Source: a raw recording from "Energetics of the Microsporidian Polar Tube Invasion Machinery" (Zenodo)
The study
The authors film live spores of the microsporidian Anncaliia algerae in a polar tube germination assay, in media containing 0 to 4% methylcellulose, a thickener that raises the viscosity of the medium. The polar tube is the organism's invasion apparatus.

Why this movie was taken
It is one of many single-spore recordings collected to compare viscosities; this one is a 0% control. It is one greyscale channel of high-speed transmitted light (exact contrast method uncertain) with no fluorescent marker; brightness reflects refraction and focus. There are 217 frames, 7.59 ms apart (about 132 per second), from 0 to 1.64 s. Time 0 is only the start of the clip; the germination trigger, its timing and the temperature are unknown. The field is 7.6 by 65.1 µm, 0.0762 µm per pixel after 2x enlargement, with light smoothing and a nonlinear contrast curve that boosts faint detail. The spore starts at the bottom. The authors deposited a row of tiles, restacked as consecutive frames (order inferred). The strip was probably digitally straightened, so shapes and curvature are not reliable; other spores may come into view.

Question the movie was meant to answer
How do the spore and its polar tube behave over time in medium without added thickener?

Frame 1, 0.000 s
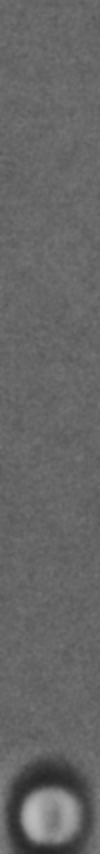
The organism is a spore of *Anncaliia algerae*, a parasite that must deliver its contents into a host cell. From other work on microsporidia, a stiff wall of protein and chitin encloses the infectious cell, the sporoplasm, with its nuclei. Around it lies the polar tube, coiled and anchored at the front end, along with the layered polaroplast membranes and a posterior vacuole. On germination, water entry is thought to raise internal pressure until the tube bursts through the thin anterior wall, probably turning inside out as it lengthens. Within about a second it can extend to many times the spore's length, and the sporoplasm is then squeezed through a bore far narrower than itself. Thickened medium should load this machinery with extra drag; this spore, in medium without thickener, shows how it performs without that load.

At present the spore has not visibly fired. Its body is compact and strongly refractile inside a dark rim, as expected if the dense contents are still packed within the wall, and the medium ahead holds no tube, including in the close-up. A faint darker band inside the spore cannot be assigned to an organelle without a label. Whether pressure is already building cannot be seen, so the spore could be dormant or already triggered.

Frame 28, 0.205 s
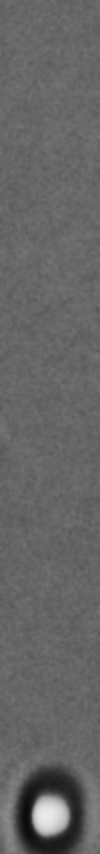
The spore still holds its polar tube, since nothing projects from it into the medium ahead. Its optical appearance does change, though. The refractile core narrows by roughly a third and brightens, its dark surround contracts, and the faint internal band disappears. About 70% of this happens in the first 0.1 s; it then slows but does not stop.

A true loss of volume on this scale is unlikely, because the chitin-containing wall is stiff and no contents are seen leaving. Water entry alone fits poorly too: it would swell or dilute the contents, and dilution would tend to make them less refractile. More likely the distance between spore and focal plane is changing, so the core's apparent size is not a measure of the spore's volume. In two other recordings from this set, unfired neighbouring spores change contrast together as the focal plane drifts, so the spore here need not have moved at all; settling or tilting would look similar. Early internal rearrangement is possible, but these frames cannot separate it from focus.

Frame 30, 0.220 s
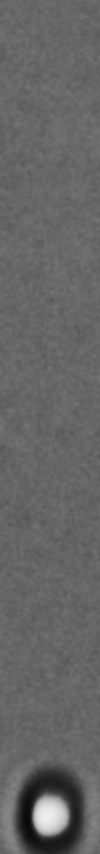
The spore stays unfired: no polar tube emerges into the medium ahead, and the core keeps its position and length. Its slow optical change has not stopped, however. The refractile core narrows by a further 3% or so in these 15 ms, too little to notice by eye but at least as fast as just before. The drift in focus, depth or tilt that probably causes this is therefore still under way, and it gives no sign that germination has started or paused.

Even so short an interval is informative. Polar tubes of *A. algerae* have been reported to reach up to 300 µm/s (PMC10468886), so a tube firing at even a third of that speed would already have advanced more than a micrometre, unless it left the focal plane or was still hidden in the dark fringe. The wall and anterior cap therefore probably still hold the coiled tube in place. Pressure could be rising behind them without showing, because a stiff wall would yield little before the cap gives way.

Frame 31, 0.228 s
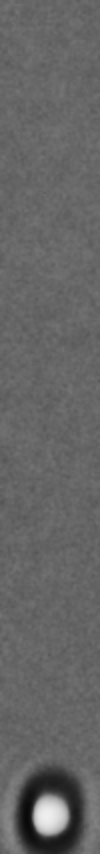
The spore is still unfired and has not visibly changed over this single 7.6 ms step. No polar tube crosses the medium ahead, where only fine grain differs between the two moments. The refractile core keeps its length and position and narrows by only about 1%, a continuation of the earlier slow optical drift rather than a new event, so the contents still appear to be held within the wall.

A tube extending at a hundred or so micrometres per second, well within the reported range for this species (PMC10468886), would cover just under a micrometre in this time. A tip that had only just broken through could therefore still be hidden in the dark fringe around the spore, so these frames rule out a long, in-focus tube but not the very first moment of firing. They also cannot show whether pressure is building behind the anterior cap.

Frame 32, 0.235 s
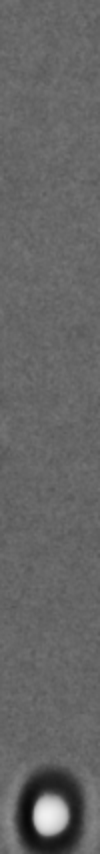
The spore still holds its polar tube and has not visibly changed in this 7.6 ms step. Its refractile core narrows by less than 1%, still part of the slow optical drift, and the differences in the medium ahead are only shifting grain, with no line leading back to the spore.

The continued absence of a tube tightens the limits on when firing could have begun. The dark fringe ahead of the core is a little over 2 µm deep, so a tube advancing at a hundred or so micrometres per second would take up to about 20 ms, or two to three frames, to clear it. An in-focus tube at that speed therefore probably had not emerged by about 0.21 s, though a later start could still be hidden. Stillness of the spore says little about its internal pressure.

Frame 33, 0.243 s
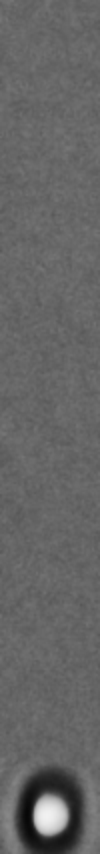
The spore remains unfired, with no visible change over this 7.6 ms step. Its refractile core keeps its length and position and narrows by only about 1%, and no line joins the spore to the medium ahead, where only the grain differs. By the same reasoning as before, an in-focus tube moving at a hundred or so micrometres per second probably had not emerged by about 0.22 s.

The core's sustained refractility gives no sign that the spore has lost its dense content, although the slow drift in its apparent width means that brightness is a poor gauge. In other microsporidia, spores that have discharged their contents can turn optically dark, but that change comes with or after tube extension, so its absence here cannot show whether germination has been triggered. Polaroplast swelling or rising pressure behind the anterior cap could be under way without being resolved in this view.

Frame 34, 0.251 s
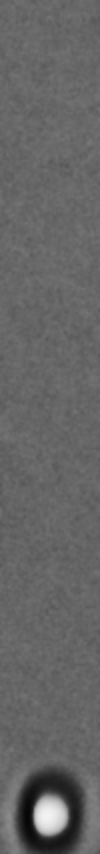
The spore remains unfired and has not visibly changed over this 7.6 ms step. No polar tube leads from it into the medium ahead, where only unconnected grain differs. By the earlier reasoning, an in-focus tube moving at a hundred or so micrometres per second probably had not emerged by about 0.23 s.

Over the last 45 ms the refractile core has nevertheless narrowed by about 7% while keeping its length and place. That slow, even drift has run since the start of the clip with no tube appearing, so it is more likely a change of focus or tilt than a stage of germination. The missing tube, rather than any stillness of the spore, is the evidence that the anterior cap is still closed. It does not separate a dormant spore from a triggered one, because a stiff wall could hide rising pressure until the cap yields.

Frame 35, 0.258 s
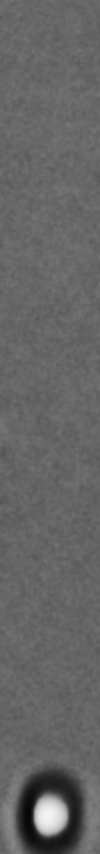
The spore is still unfired and did not visibly change over this 7.6 ms step. The faint patches in the medium ahead do not persist from one frame to the next or line up into a tube leading back to the spore. By the earlier reasoning, an in-focus tube at a hundred or so micrometres per second probably had not emerged by about 0.24 s.

The spore stays in place to within a few hundredths of a micrometre while its core goes on narrowing by about 1% per frame. The optical shift is therefore not a movement that has finished, and it has not run straight on into tube extension either; a slow drift of focus or tilt explains it best. Water entry and polaroplast swelling behind a closed anterior cap remain possible, since they need not alter the spore's outline in this view.

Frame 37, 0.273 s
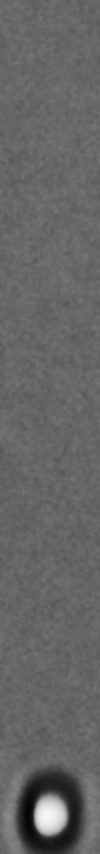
The spore is still unfired and did not visibly change over these 15 ms. The medium ahead shows only grain that rearranges from frame to frame, with no tube leading back to the spore. By the earlier reasoning, an in-focus tube at a hundred or so micrometres per second probably had not emerged by about 0.25 s.

The refractile core has narrowed by about 10% over the last 70 ms while brightening slightly and holding its position and length. Loss of dense contents would be expected to make it less refractile, so this is not a sign of leaking or gradual emptying, and the contents are probably still packed behind a closed anterior cap. If the spore has been triggered, this would fit a mechanism in which the wall and cap hold until they give way abruptly, but a dormant spore would look identical, so the absence of a tube is not evidence that pressure is rising.

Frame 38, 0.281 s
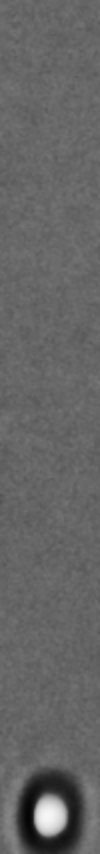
The spore may be just beginning to respond. Its refractile core shifts backward, away from the side where a tube would emerge, by about 0.03 µm in this 7.6 ms step, several times the scatter of the preceding frames. Pushing a tube out of the front would drive the body slightly backward, so this could be the first recoil, although a single step this small does not prove it.

No polar tube leads from the spore into the medium ahead, even with the faint detail brightened. By the earlier reasoning, an in-focus tube at a hundred or so micrometres per second probably had not emerged by about 0.26 s, but one that has only just broken through would still lie within the dark fringe. The coiled tube and sporoplasm are therefore probably still almost entirely inside the wall. The core keeps narrowing slightly as before, which adds nothing about the state of the anterior cap.

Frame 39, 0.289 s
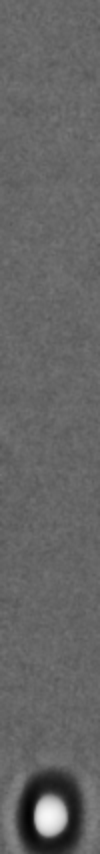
The spore is probably starting to fire. Its body moves backward again, making about 0.05 µm over the last two frames, as recoil from something pushed out at the front would predict. A faint, slightly bright patch now lies against the front of the dark fringe, where a tube would first appear, but it is close to the grain and does not yet form a line.

The polar tube is therefore not resolved, and the first fraction of its length could be hidden by the fringe or lie out of focus. By the earlier reasoning, an in-focus tube at a hundred or so micrometres per second probably had not emerged by about 0.27 s. A small slip of the spore on the glass would look similar, so opening of the anterior cap is an inference here. The sporoplasm presumably remains inside the wall.

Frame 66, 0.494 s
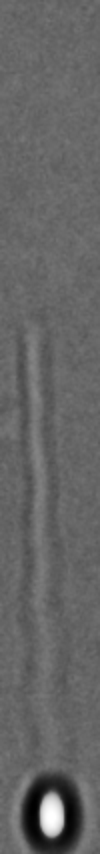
The spore has fired. Its body recoils backward by about 0.1 µm, mostly by 0.31 s, and shifts slightly sideways as a faint line appears ahead of it at about 0.32 s. The line becomes a continuous polar tube reaching roughly 34 µm beyond the dark fringe by 0.494 s. The tip accelerates throughout: under about 100 µm/s until 0.38 s, near 130 µm/s for the next 40 ms, then nearly 300 µm/s over the last 70 ms. This probably reflects pressure driving the tube through the opened anterior cap, with new length added by eversion at the tip, though these frames cannot show eversion. Tilt toward the focal plane could exaggerate the acceleration, since the tube is blurred near the spore and crisper distally.

The refractile core narrows by about a quarter without shortening. A tube 0.1–0.2 µm wide (PMC10468886) would hold too little to explain an equal volume loss. The narrowing continues the drift that ran before firing, and a fixed fleck far from the spore comes into view over the same period, so a slowly changing focal plane is the likeliest cause. No sporoplasm is visible leaving.

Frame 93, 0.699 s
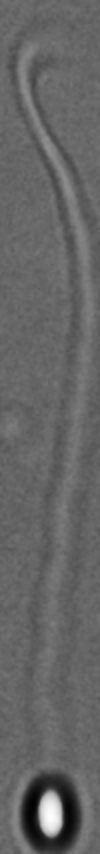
The polar tube keeps extending, but its forward advance falls sharply and then stops. The tip covers another 12 µm or so by 0.53 s at roughly 330 µm/s, slows to about 100 µm/s, and reaches some 56 µm beyond the dark fringe by 0.63 s. After that its end gains no ground and curls into a hook. The slowing could mean that driving pressure is falling, resistance is rising, or little coiled tube remains. However, the end blurs as it bends, so the tube may still be lengthening out of focus.

The shaft also bows sideways by about 3 µm, and a distal kink sharpens, then relaxes into a smooth curve. The extended tube is therefore flexible. New length pushing against drag or a contact at the tip could buckle it, although straightening of the strip makes its exact shape uncertain.

The spore's refractile core does not visibly change, so core size gives no measure of emptying. Sporoplasm passage is not visible.

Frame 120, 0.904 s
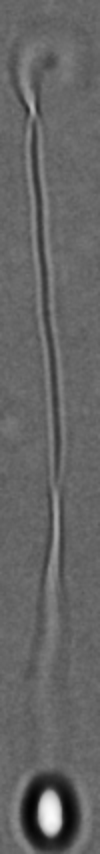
The polar tube has stopped gaining forward ground and is now reshaping. The mid-shaft swings back about 3 µm, mostly by 0.8 s, so the sideways bow nearly disappears while the hooked end stays roughly in place. Elastic recoil, slowed only by the drag of unthickened medium, could explain this fast-then-slow movement.

The bow may not simply have relaxed, however. A stretch of shaft changes from a bright line to a dark centre with bright edges, which probably means that it has crossed the focal plane while the parts on either side have not, so the tube now arches in depth. It is not evidence of splitting or of swelling by cargo. The stretch lengthens from about 9 µm at 0.78 s to some 14–16 µm by 0.87 s, then gains about 10 µm more in only two or three frames near 0.88 s. In that step a bend nearer the spore, which had stayed fixed for about 0.1 s, straightens by roughly half a micrometre. The shaft was probably held there, perhaps by the glass, and then let go. Extra length, from growth at the blurred end or from the earlier bow, could have fed the arch.

The spore's refractile core is unchanged, and no sporoplasm is visible passing or emerging.

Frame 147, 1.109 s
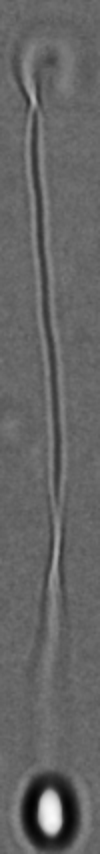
The shaft of the polar tube is settling, with changes that are small and slowing. The arched, out-of-focus stretch lengthens from about 28 to 30–31 µm, mainly because its spore-side boundary moves about 2 µm toward the spore, most of it by about 0.97 s. The tip-side boundary shifts outward by under 1 µm. The shaft hardly moves sideways, so it is probably still tilting or rising slightly in depth as leftover bending relaxes against the drag of the medium.

The end of the tube does not advance, but its hook looks more complete: a faint return limb becomes clearer and extends about 1 µm back toward the spore. A J-shaped hook at the tip is known from extruded *A. algerae* tubes (PMC10468886). The tube may therefore still be adding a little length around the curl, which forward reach would miss, or an existing limb may simply be coming closer to focus.

The spore's refractile core is unchanged, and no sporoplasm emerges visibly at the hook. Cargo could still be moving through the tube unseen, because recordings of other firings describe a phase of constant tube length before cargo emerges (PMC10381864).

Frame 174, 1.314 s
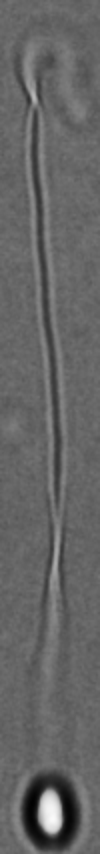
The polar tube is probably still lengthening slowly at its far end. The return limb of the hook creeps about 2 µm back toward the spore and slightly away from the shaft, at roughly 10 µm/s, some thirty times slower than the fastest earlier advance. The shaft-side limb of the hook and the neighbouring shaft hold their places, so new length is probably being added at the tip, as eversion there would predict, with little driving pressure or uneverted tube left. Alternatively, an existing limb may be rising toward focus, since its end also becomes more distinct.

That rounded end is only modestly brighter, so it is not good evidence for emerging sporoplasm. The out-of-focus arch barely changes, which suggests that most of the shaft's elastic relaxation is over, and the spore's refractile core stays the same.

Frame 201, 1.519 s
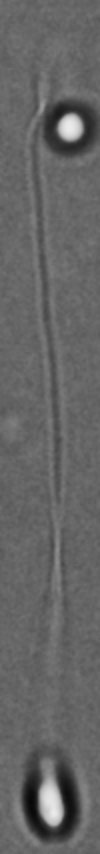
The spore is probably delivering its sporoplasm. Until about 1.43 s the end of the hook barely advances, so tube growth seems nearly over. Between 1.442 and 1.450 s a rounded, refractile body appears exactly where the return limb ended, and by 1.519 s its core has widened from about 1.2 to 1.9 µm and brightened. Cargo emerging from the tube opening and rounding up within its own membrane fits this site, speed and growth, roughly 1.1–1.2 s after the tube was first seen. A free spore drifting into focus fits poorly, because the hook bends as the body appears; two other recordings without thickener show the same sequence.

The shaft also loses about half its contrast. The fading starts near the spore at about 1.46 s and runs toward the tip within about 30 ms, as expected if the trailing end of dense cargo is passing along or the tube is narrowing behind it, although tilting could contribute.

Meanwhile the spore itself starts to creep toward the tube, by about 0.4 µm up to 1.51 s and with increasing speed. In the last frame alone its core shows a narrow, dim neck toward the tube and its surround becomes lopsided, probably because the spore moved or tilted during the exposure. Emptying of the spore is not resolved.

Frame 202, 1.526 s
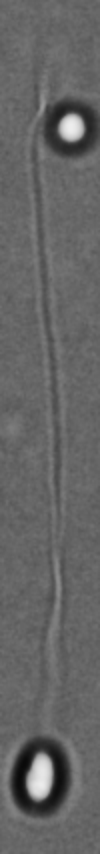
The spore body jumps about 2 µm toward its own tube and slightly sideways in a single 7.6 ms step, roughly 250–300 µm/s if the motion filled the interval. The more distal tube and the rounded body at the far end hold still, so this is not a shift of the whole field. The spore had already been creeping the same way for about 70 ms with gathering speed, so a pull toward the tube was probably acting before the body broke loose from the glass. In other recordings of *A. algerae*, the tube shortens rapidly once the sporoplasm is released (PMC10468886), and such shortening could supply that pull. The first stretch of shaft bends to follow the sideways part of the jump, so released strain or tipping of the spore probably adds to it. Recoil from forward-expelled cargo would instead push the spore backward.

The narrow neck vanishes and the dark surround is a closed oval again, as expected if the neck was motion or tilt within one exposure and not a deformed wall. The core stays strongly refractile, giving no clear sign of emptying, although the distal body still fits delivered sporoplasm.

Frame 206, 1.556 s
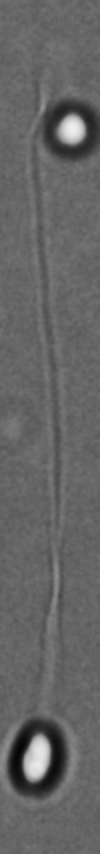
The spore keeps moving toward its tube, but far more slowly than in the jump. It advances about 1.4 µm in 30 ms, roughly 45–50 µm/s, mostly along the tube axis and in uneven steps, with the largest, about 0.6 µm, just before 1.549 s. This stop-and-go motion could reflect a spore dragging over the glass.

The rounded body and distal shaft hold nearly still, so the distance between the two ends is shrinking. The shaft near the spore does not bow out further; its bend becomes a smoother slope. The tube is therefore probably shortening and pulling the spore in, as reported after sporoplasm release in this species (PMC10468886). Slack hidden by arching in depth would look similar.

The distal body stays round and refractile and widens slightly, from about 1.9 to 2.0 µm, consistent with sporoplasm still filling or rounding up. The spore's core tilts a little but keeps its length and brightness, so emptying is still not evident.

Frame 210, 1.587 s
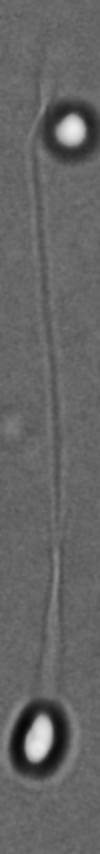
The spore keeps closing on its tube at an almost unchanged average rate, about 1.4 µm in 31 ms (roughly 47 µm/s). The steps are uneven: about 0.2 µm, then 0.65, then two of about 0.3. Because the average has not slowed since the previous interval, a simple decaying recoil from the jump looks less likely over this period. A lasting pull by a shortening tube, resisted intermittently by the glass, would fit. It need not be strong, since a few piconewtons would probably move so small a spore through unthickened medium.

The distal shaft and rounded body stay in place, and the stretch nearest the spore straightens slightly instead of bowing sideways. This supports shortening, but that stretch is blurred and could hide slack in depth.

The rounded body still enlarges a little, by about 8% in area, levelling off near 2.05 µm across. That fits the last of the sporoplasm arriving or rounding up better than an unrelated spore, although a change of focus could add to it. The germinated spore's core keeps its length and brightness, so emptying is still not evident.

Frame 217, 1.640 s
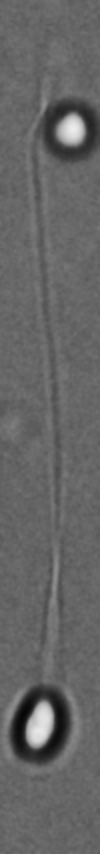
The germinated spore is still drawing toward its tube, but the pull is weaker or meets more resistance than before. It advances about 1.1 µm in 53 ms, roughly 20 µm/s, less than half its previous rate. Within this interval the steps are small, even and no longer slowing, so a steady weak pull by a shortening tube fits at least as well as an elastic recoil that is running down.

The distal shaft and rounded body stay put, and the stretch nearest the spore does not bow sideways. In-plane slack is therefore not accumulating visibly, although a tube arching in depth could still hide some. Since just before the jump, the spore has closed in by around 6 µm, roughly a tenth of the tube's reach.

The rounded body neither grows nor moves, consistent with finished sporoplasm delivery. The spore's core remains bright and equally long as the clip ends, but this does not argue strongly against delivery: in two other recordings without thickener, fired spores also stay refractile, at least at their margins, after a body has formed at the tube end. Emptying is simply not resolved here.

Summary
A microsporidian spore infects by firing a coiled polar tube. In the standard model, built from other work, internal pressure everts the tube and then drives the sporoplasm through it. This *Anncaliia algerae* spore showed a slow optical narrowing from the start, probably drifting focus. It began to recoil backward at about 0.28 s, and a tube was clear by about 0.32 s. The tip accelerated from under 100 µm/s to a peak near 330 µm/s around 0.5 s, slowed abruptly, and stopped gaining ground by 0.63 s, roughly 56 µm ahead of the spore. Its end curled into a hook, and the shaft bowed, then relaxed and probably arched in depth, partly in a sudden release near 0.88 s. The return limb of the hook crept on at about 10 µm/s, perhaps as residual growth. At 1.44–1.45 s a rounded, refractile body, probably the sporoplasm, appeared at the tube's end and grew to about 2 µm across. The shaft faded from the spore end toward the tip by about 1.5 s. The spore crept toward its tube from about 1.45 s, jumped at 1.526 s, and kept closing in, about 6 µm in all, slowing to 20 µm/s.

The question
The movie answers partly. Without thickener, this spore extended its tube in about 0.3 s, with accelerating advance, abrupt slowing and little forward gain afterward (0.281–0.699 s). The flexible shaft then reshaped (0.699–1.314 s), a probable sporoplasm appeared about 0.8 s after maximum reach (1.44–1.519 s), and the spore moved toward its tube (about 1.45–1.640 s). This sequence of elongation, stasis and shortening after release matches earlier descriptions of the species (PMC10468886, PMC10381864). Eversion, cargo passage and spore emptying are not resolved directly. Blur and strip straightening make true tube length and speed uncertain. One spore cannot show the effect of viscosity; that needs many spores in thickened media, measured the same way.

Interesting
1. The spore begins closing on its tube as the distal body appears, first creeping, then jumping. The tube probably shortens once cargo leaves, with release from the glass making the motion jerky; hidden slack could contribute. The movement is certain; shortening is likely. Test it with a labelled tube imaged in three dimensions, comparing tethered and free spores.

2. The distal body appears long after forward advance ends, within about two frames, and the shaft then fades from spore to tip in about 30 ms. Dense cargo may fill the tube during the static phase and leave it quickly at the end; tube narrowing or tilt could add to the fading. Another unthickened recording shows the same fading order. Confidence is fairly high that the body is cargo, moderate on what the fading reports. Label nuclei and sporoplasm membrane and time their passage.

3. The spore's core narrows before and during firing, yet stays bright after apparent delivery. The narrowing is probably focus, since it starts well before firing and a fixed fleck comes into view over the same period. Residual membranes or an expanded vacuole might keep the spore refractile. I am confident it stays bright, not why. Combine quantitative phase imaging at fixed focus with nuclear, vacuolar and membrane dyes.

